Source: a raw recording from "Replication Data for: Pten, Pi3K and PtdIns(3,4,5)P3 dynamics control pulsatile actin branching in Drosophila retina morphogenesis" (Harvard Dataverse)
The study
The authors film living Drosophila retinas (pupal, inferred) by confocal microscopy, mostly one projected stack a minute for about an hour. Wild-type eyes are compared with pten3, Pi3K21B and Rac1 Rac2 mutant eyes, Rac1 overexpression and Pi3K-CAAX clones, using reporters of junctions, F-actin, myosin II, Abi, PIP3, Rac1, Pi3K and Pten.

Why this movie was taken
It is one of several recordings of eyes overexpressing Rac1 (GMR-GAL4, UAS-Rac1, UAS-dicer), collected for comparison with other genotypes. The file name suggests a shift from 18 to 25 °C, timing unknown; exact age is not recorded. Single face-on view of ommatidia: in general, four cone cells inside two primary pigment cells, surrounded by lattice cells and bristles. Green: Utrophin::GFP (F-actin). Magenta: Sqh::mCherry (myosin II). Overlap is white. 66 frames about 60 s apart, 0 to 65.0 min; 0.133 µm per pixel. No stimulus is recorded. Stacks were z-aligned, Gaussian-smoothed and projected, then downscaled with fixed contrast. The eye is curved and the slab thin, so changes in visible area or brightness can reflect focus drift or bleaching, and whole-field jumps are probably stage, focus or animal movement.

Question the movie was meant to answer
How are F-actin and myosin II distributed in a Rac1-overexpressing retina, and do their levels or the cell shapes and contacts change over about an hour?

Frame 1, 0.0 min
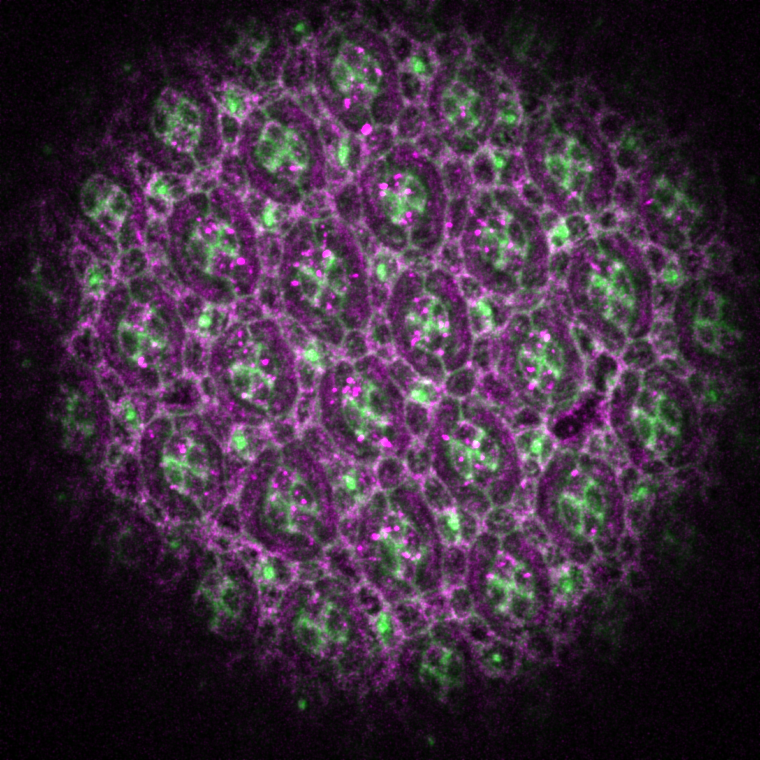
The pupal retina is an epithelium of repeating ommatidia, each with four cone cells enclosed by two primary pigment cells, and with lattice cells and bristle groups filling the spaces between units. In normal retinas, lattice cells narrow into a regular hexagonal mesh as their contacts lengthen and shorten in pulses. Known work attributes expansion largely to branched actin, which Rac1 promotes through the SCAR/WAVE complex (containing Abi) and Arp2/3, and contraction to myosin II. Here GMR-GAL4 raises Rac1 across the eye, so the movie asks whether excess Rac1 shifts that balance.

At the start, the cell types are already specified and the ommatidia assembled. F-actin, reported by Utrophin::GFP, is concentrated in the cone cell clusters and is brightest in compact spots between ommatidia, probably bristle cells. Myosin II, reported by Sqh::mCherry, spreads through the primary cells and lattice, overlaps F-actin along many lattice borders, and forms bright puncta mostly over the cone cells; these could be myosin clusters or mCherry aggregates. The lattice is disordered: many cells are small and rounded, and often more than one separates neighbouring ommatidia. Excess Rac1 may have disrupted lattice shaping, but incomplete patterning at a younger age could contribute. One frame cannot show whether contacts are pulsing.

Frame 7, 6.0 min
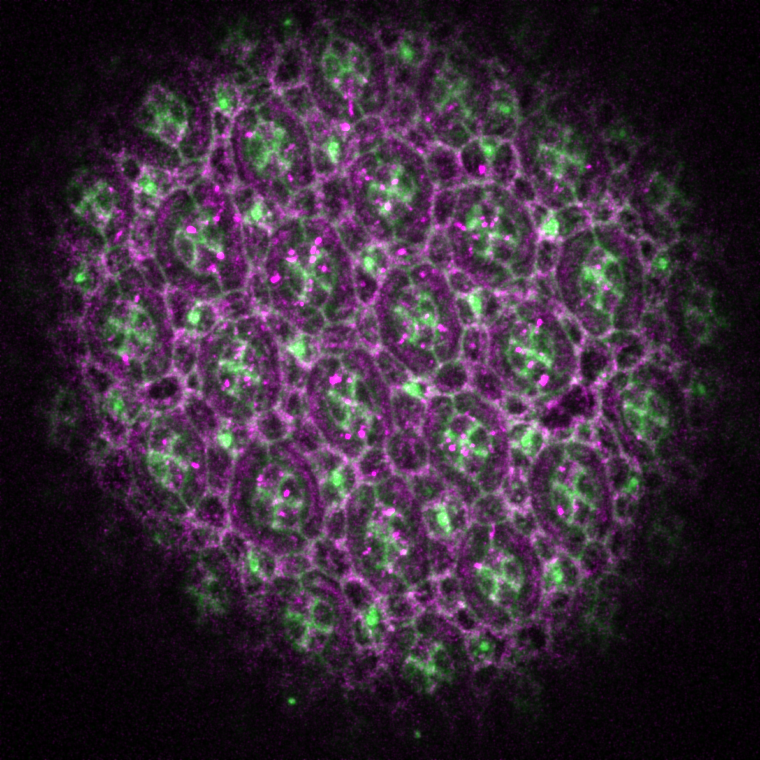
The lattice cells are changing shape locally while the ommatidia keep their architecture. Between two central ommatidia, one small rounded lattice cell has a broader apical profile by 6 min, while a cell near the neighbouring bristle group looks flatter. Around an upper bristle group, pale apical areas have also opened up. Such opposite changes in nearby cells are hard to explain by drift alone and suggest that contractile and expansive forces are still acting, although tilt or a focal shift could contribute. Two time points do not establish a repeated pulse, and no neighbour exchange is clear.

The Sqh::mCherry puncta rearrange from minute to minute within cone and primary cells, sometimes appearing as short streaks. Their mobility, with little matching F-actin, favours mobile aggregates or vesicle-associated protein over a stable contractile network, so they are probably a poor measure of tension. Cone cell F-actin and the compact bristle-associated spots persist, with no sustained gain or loss of either reporter.

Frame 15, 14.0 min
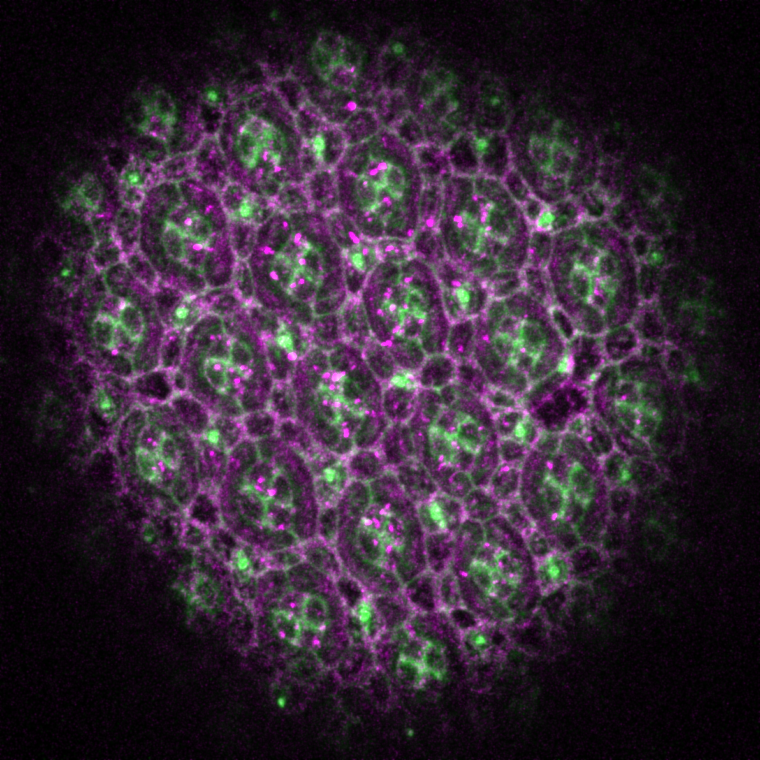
The lattice cells keep remodelling, and some of the shape changes now reverse. A dark lattice cell at the opposite side of the eye shrinks to about 18 µm² by 9 min and regrows to about 22 µm² by 14 min, while the rounded lattice cell between two central ommatidia stays near 18–20 µm². Changes that differ between cells favour local contraction and expansion over a purely global shift, though the eye has also tilted: ommatidia at one edge dim as others sharpen. No cell clearly swaps neighbours, so these fluctuations do not yet tidy the lattice.

The largest, weakly labelled lattice cell expands from about 19 to 27 µm² between 8 and 11 min. On its contact with a smaller dark neighbour, a compact F-actin spot appears from about 9 min, with a fainter one at the contact's other end, and both are still there at 14 min. The repeating pattern predicts a bristle group a few micrometres away, so a bristle cell coming into the slab remains possible, but the position also fits actin assembly at this one contact. The border between the two cells is still present at 14 min, although weaker than at 12 min.

The Sqh::mCherry puncta cluster into streaks around 10–11 min and then disperse, again suggesting mobile cargo or aggregates. Junctional myosin shows no sustained change.

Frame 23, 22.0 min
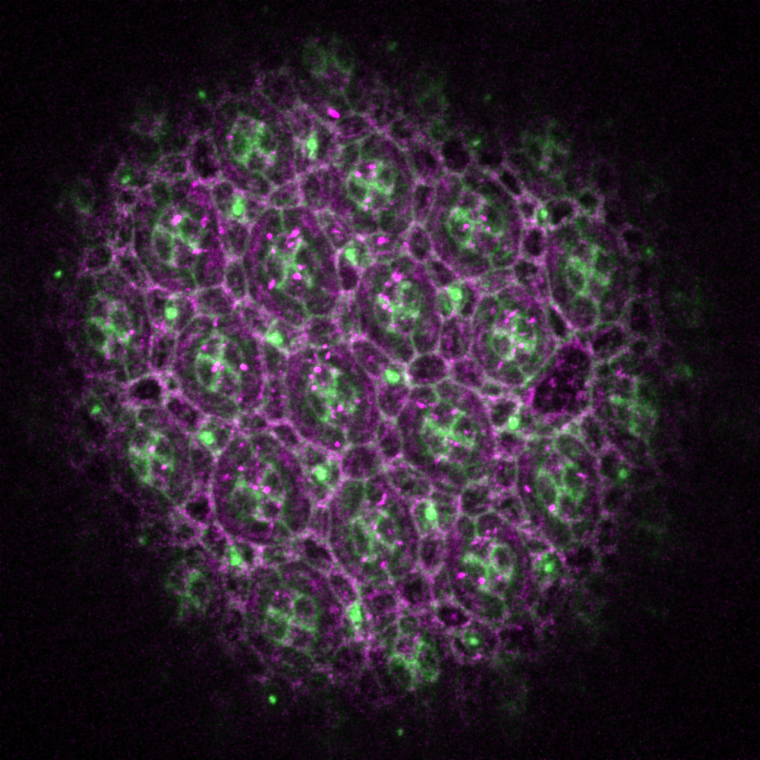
The large, weakly labelled lattice cell and its smaller dark neighbour become one continuous profile. The border between them, still visible at 14 min, disappears by 15–16 min and does not return by 22 min, although the borders around them stay visible. The joint profile gains about 10 µm² in the minute after 14 min, more than the 5–8 µm² dark area of the small cell, and reaches about 43 µm² by 22 min, the largest lattice profile in view. The compact F-actin spot beside this contact dims in the same minute, and myosin II forms a short bright streak along the flank of the contact from about 13 to 16 min.

Loss of a border followed by rounding into one cell is how epithelial cells fuse in wounded Drosophila pupae, where cytoplasm was shown to mix [PMC13597085]. F-actin foci built by Rac, SCAR and Arp2/3 also mark myoblast fusion sites [PMC4546610]. Fusion favoured by excess Rac1 is therefore a good guess, but nothing here reports cytoplasmic mixing. The neighbour could instead have lost its junctions or slipped below the slab, and ommatidia at the upper edge dim as the eye tilts.

Elsewhere, the dark lattice cell at the opposite side of the eye widens to about 25 µm² at 15–16 min and shrinks again to about 18 µm² by 19–22 min, so reversible pulsing has better support. Neither junctional reporter shows a sustained change.

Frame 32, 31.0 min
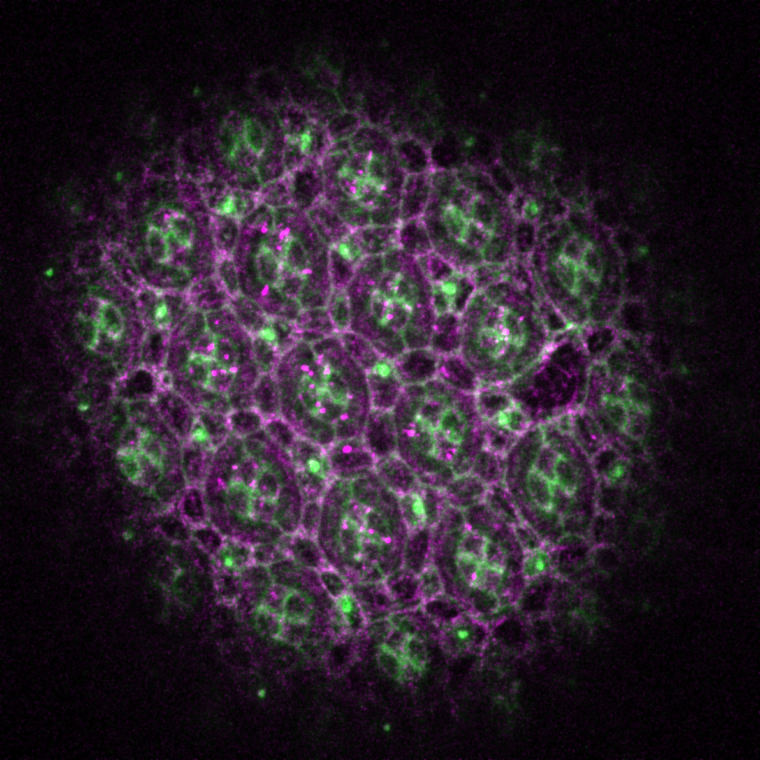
The joined, weakly labelled lattice cell grows a little more, to about 47–50 µm² by 24–27 min, then holds its area and changes shape. No border reappears inside it, so the loss seen at 15–16 min is lasting. Its upper end narrows while a corner extends between the adjoining ommatidium and bristle group. From about 28 min the Utrophin::GFP signal rises sharply where this upper end meets the ommatidium and another small dark lattice cell, and it persists at 31 min, consistent with local F-actin assembly or bundling. The border with that small cell remains intact, so F-actin enrichment alone does not open a contact. Myosin II shows no comparably distinct increase there, and the border may partly have rotated into the slab.

Elsewhere, a dark apical profile beside a bristle-associated F-actin spot opens from a thin slit, becoming widest around 29–30 min, while the lattice cell between the central ommatidia enlarges only slightly. Remodelling is therefore local and unsynchronised, with no clear neighbour exchange.

Sqh::mCherry puncta form a brief streak over a central ommatidium at 24 min, and single bright puncta also appear within lattice cells, so these mobile structures are not specific to cone or primary cells.

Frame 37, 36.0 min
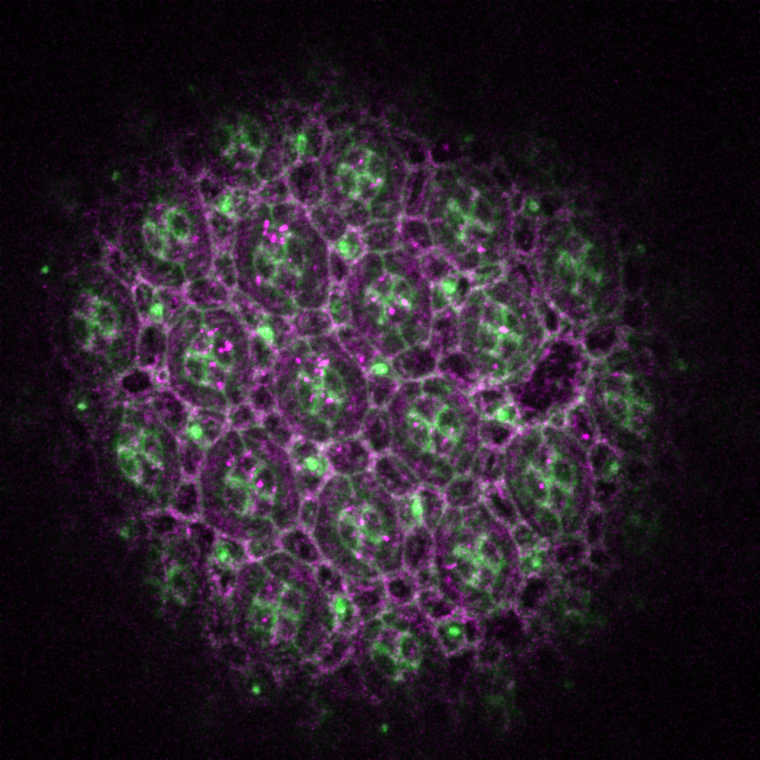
The large, weakly labelled lattice cell draws back the corner it had extended toward the bristle group. Its profile lengthens and reaches about 53 µm² by 33 min, then becomes more compact and rounded, about 45 µm², by 36 min, without clear neighbour exchange. Utrophin::GFP along its ommatidial border weakens, and the F-actin accumulation at its narrow upper end, still strong at 34 min, fades sharply by 35 min. The border with the small dark lattice cell there survives. Retraction as F-actin falls fits a transient, actin-supported protrusion, perhaps favoured by excess Rac1. Myosin II shows no matching pulse at this border, so active contraction is not established; the eye also tilts, with lower ommatidia sharpening as upper-right ones dim.

The dark profile beside a bristle-associated F-actin spot shrinks to a small remnant by 35–36 min but does not close, showing that its widening was temporary.

Sqh::mCherry puncta align over a central ommatidium's cone cells around 33–35 min, then break into a looser group, again suggesting mobile cargo or aggregates. Elsewhere, junctional F-actin and myosin show no sustained trend.

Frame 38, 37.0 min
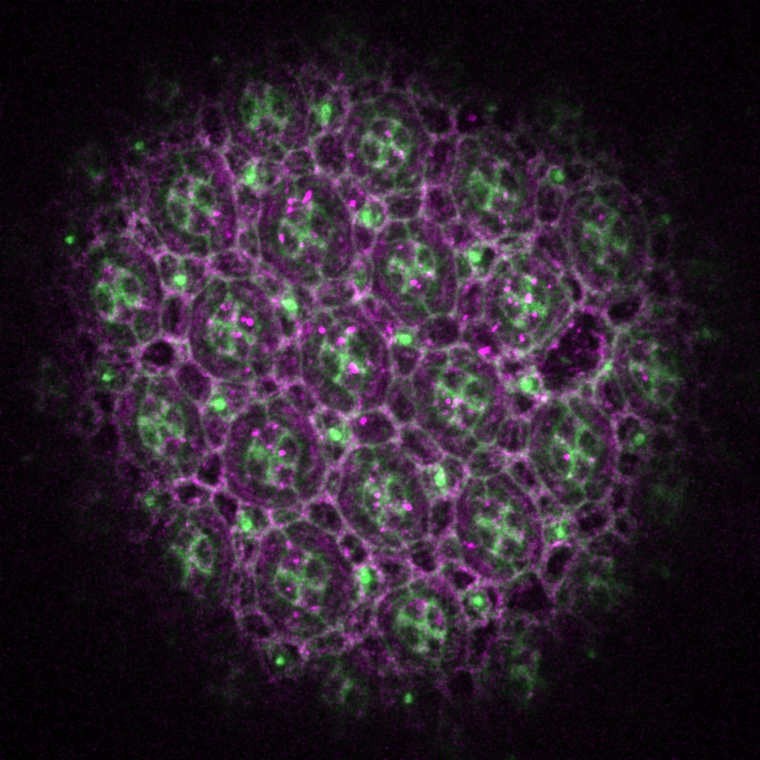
The retina moves almost as one sheet during this minute. Ommatidia, bristle groups and lattice cells shift together by a little under half an ommatidial width and keep the same neighbours, so this is probably stage or animal movement rather than tissue flow or cell rearrangement. Several peripheral ommatidia also sharpen, indicating a change in the sampled depth, so small differences in apical area or junctional brightness cannot be read as contraction. The large, weakly labelled lattice cell stays broad and compact, with no renewed corner extension toward the bristle group.

Bright Sqh::mCherry puncta become more numerous over the ommatidium beside that cell, and others appear in neighbouring lattice cells, while those over a central ommatidium regroup into fewer, larger clusters. Cone cell F-actin does not rise in parallel. This is probably mobile cargo or aggregates entering the slab, not new contractile myosin assembly. Junctional F-actin and myosin otherwise look unchanged.

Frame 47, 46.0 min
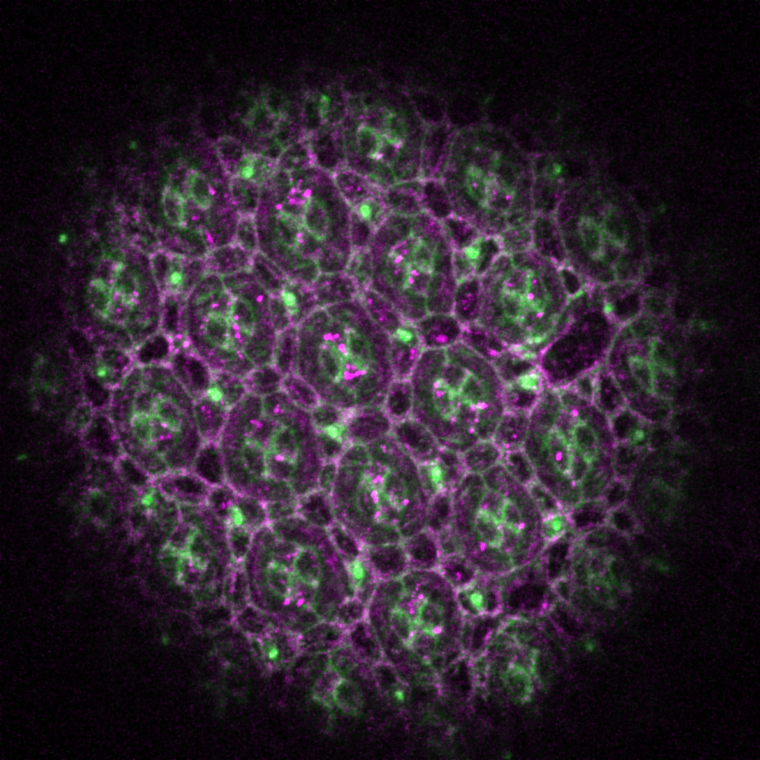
The large, weakly labelled lattice cell swells to about 51 µm² at 44 min and then tightens into a smoother oval of about 47 µm² by 46 min, slightly larger than at 37 min. F-actin builds up again at its upper end. Utrophin::GFP strengthens from about 41–44 min where the cell meets the ommatidium and the small dark lattice cell, the same contact that accumulated F-actin at 28–34 min, and by 46 min a second compact spot has formed on its contact with another dark neighbour. Actin therefore probably assembles repeatedly at this cell's contacts, as excess Rac1 could favour. Both borders are still intact. This time the accumulation accompanies rounding rather than corner extension, so F-actin enrichment here does not simply predict protrusion. Some overlapping myosin II leaves local contraction possible, but no clear pulse is resolved.

Below a central ommatidium, two small lattice cells open into rounder profiles, while the cell between central ommatidia keeps its size. Tilt contributes, since lower ommatidia sharpen as upper-left ones dim. Neighbours stay the same.

Sqh::mCherry puncta over a central ommatidium gather into coarser clusters from 43 min, without matching F-actin, still favouring mobile cargo or aggregates.

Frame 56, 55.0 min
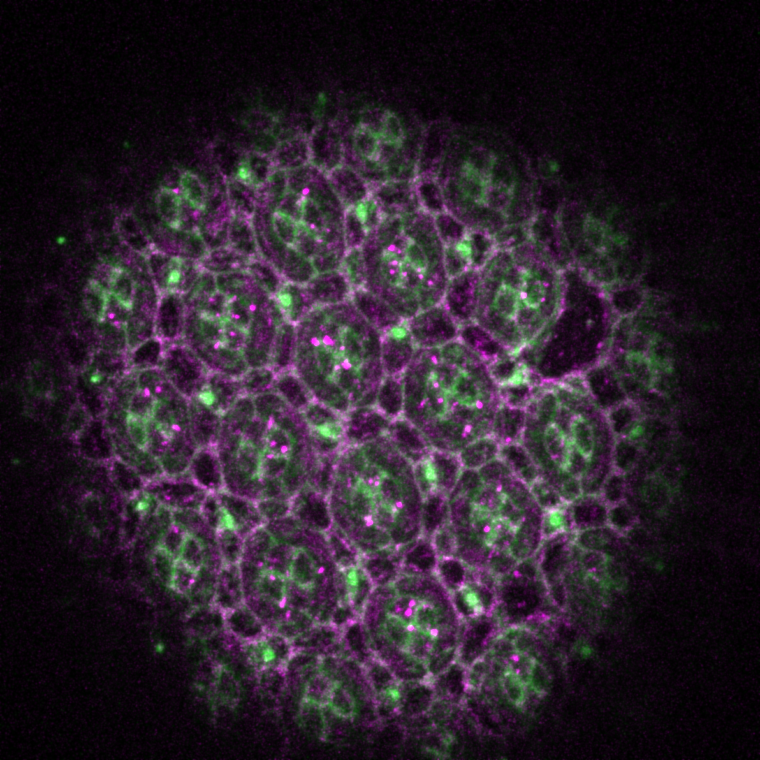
The large, weakly labelled lattice cell joins with a second dark neighbour. The small cell at its upper end, wedged against the ommatidium, keeps a sharp F-actin border with it through 51 min. The border weakens at 52, is mostly gone at 53 and is absent at 54 min, leaving one continuous profile. The joint area steps from about 53 to 64 µm² between 52 and 53 min and reaches about 67 µm² by 55 min. The other dark neighbour, which carried an equally strong F-actin spot at 46–48 min, keeps its border, so an F-actin focus does not always lead to opening.

F-actin at the lost contact was raised from about 41 to 49 min and faded before the border went. A compact myosin II focus then brightens at the end of the contact at 51–53 min, so local pulling on the failing border is possible, although a passing punctum could look the same. This repeats the 14–16 min event, which makes chance focus drift less likely. Fusion is the best guess, but junction breakdown or loss of the small cell from the plane remains possible, and upper-right ommatidia dim with tilt.

Below a central ommatidium, one of the two recently opened lattice cells narrows as a nearby cell becomes rounder, again showing unsynchronised fluctuation.

Sqh::mCherry clusters over cone cells break into discrete puncta, and a group in a bristle-adjacent lattice cell at 50–52 min soon disperses.

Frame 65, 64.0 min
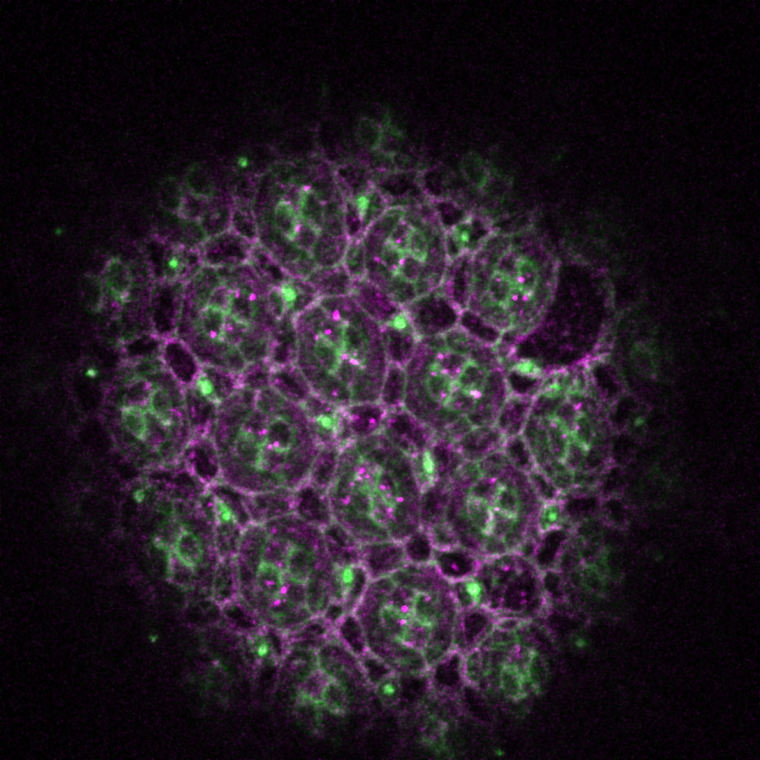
The large, weakly labelled lattice cell stays expanded at roughly 70–77 µm² through 62 min, and its lower end reaches between the adjoining ommatidium and bristle group. A thin F-actin line cuts part-way across it from its outer side at 59 min and is gone by 62 min, so neither lost border returns. Utrophin::GFP gathers in a streak at the lower tip and along the lower border by 60–62 min, then weakens by 64 min as the outline becomes broader and rounder. Myosin II follows, rising by about a third along the lower outer edge between 60 and 64 min. An F-actin rise followed by myosin II could be the cell edge starting to contract, or the cortex tightening as a joined cell rounds up.

Near the lower bristle groups, a second weakly labelled profile, blurred at 55 min, becomes a large, well-outlined cell containing Sqh::mCherry puncta. Tilt probably explains much of this, since upper ommatidia dim markedly, but a smaller lattice cell beside it also widens, so local expansion may contribute.

Over the hour, lattice cells fluctuate out of step, and the clearest topological change is the loss of two borders around one cell. Junctional F-actin and myosin II fall only slightly, as bleaching would give, and the lattice remains disordered. Linking this to excess Rac1 needs the age-matched wild-type comparison.

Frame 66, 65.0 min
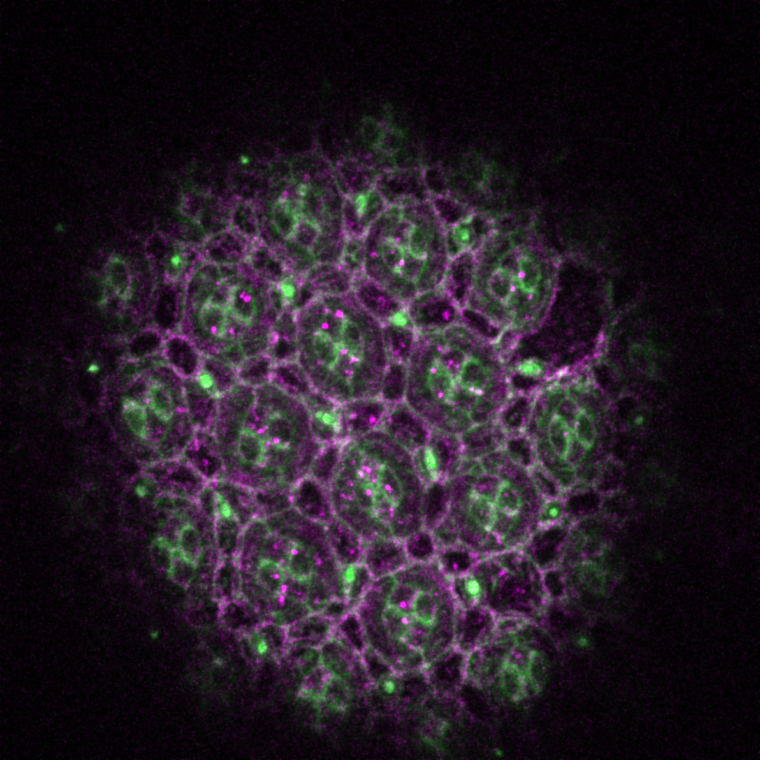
The lattice cells keep their neighbours over the last minute and shift only slightly. One lattice cell between three ommatidia, near the central one, opens into a darker, broader profile, while the small dark cell beside a lower bristle group becomes more compact. These opposite changes resemble the earlier fluctuations, but with one interval and a slight sampled-depth change they cannot be called a pulse. The second weakly labelled cell, well outlined at 64 min, already looks less distinct, which strengthens the view that focus explained much of its apparent expansion.

The large, weakly labelled lattice cell remains expanded, with no internal border. Sqh::mCherry stays enriched along its lower outer edge, as it has since about 61 min, although the signal is now slightly weaker; several minutes in one place fit edge-associated myosin better than a passing punctum. Other puncta appear inside several lattice cells without matching F-actin, again fitting mobile cargo or aggregates.

The movie therefore ends with active but unsynchronised edge remodelling in a still-disordered lattice, one greatly enlarged cell that has absorbed the outlines of two neighbours, and no sustained gain in junctional F-actin or myosin II.

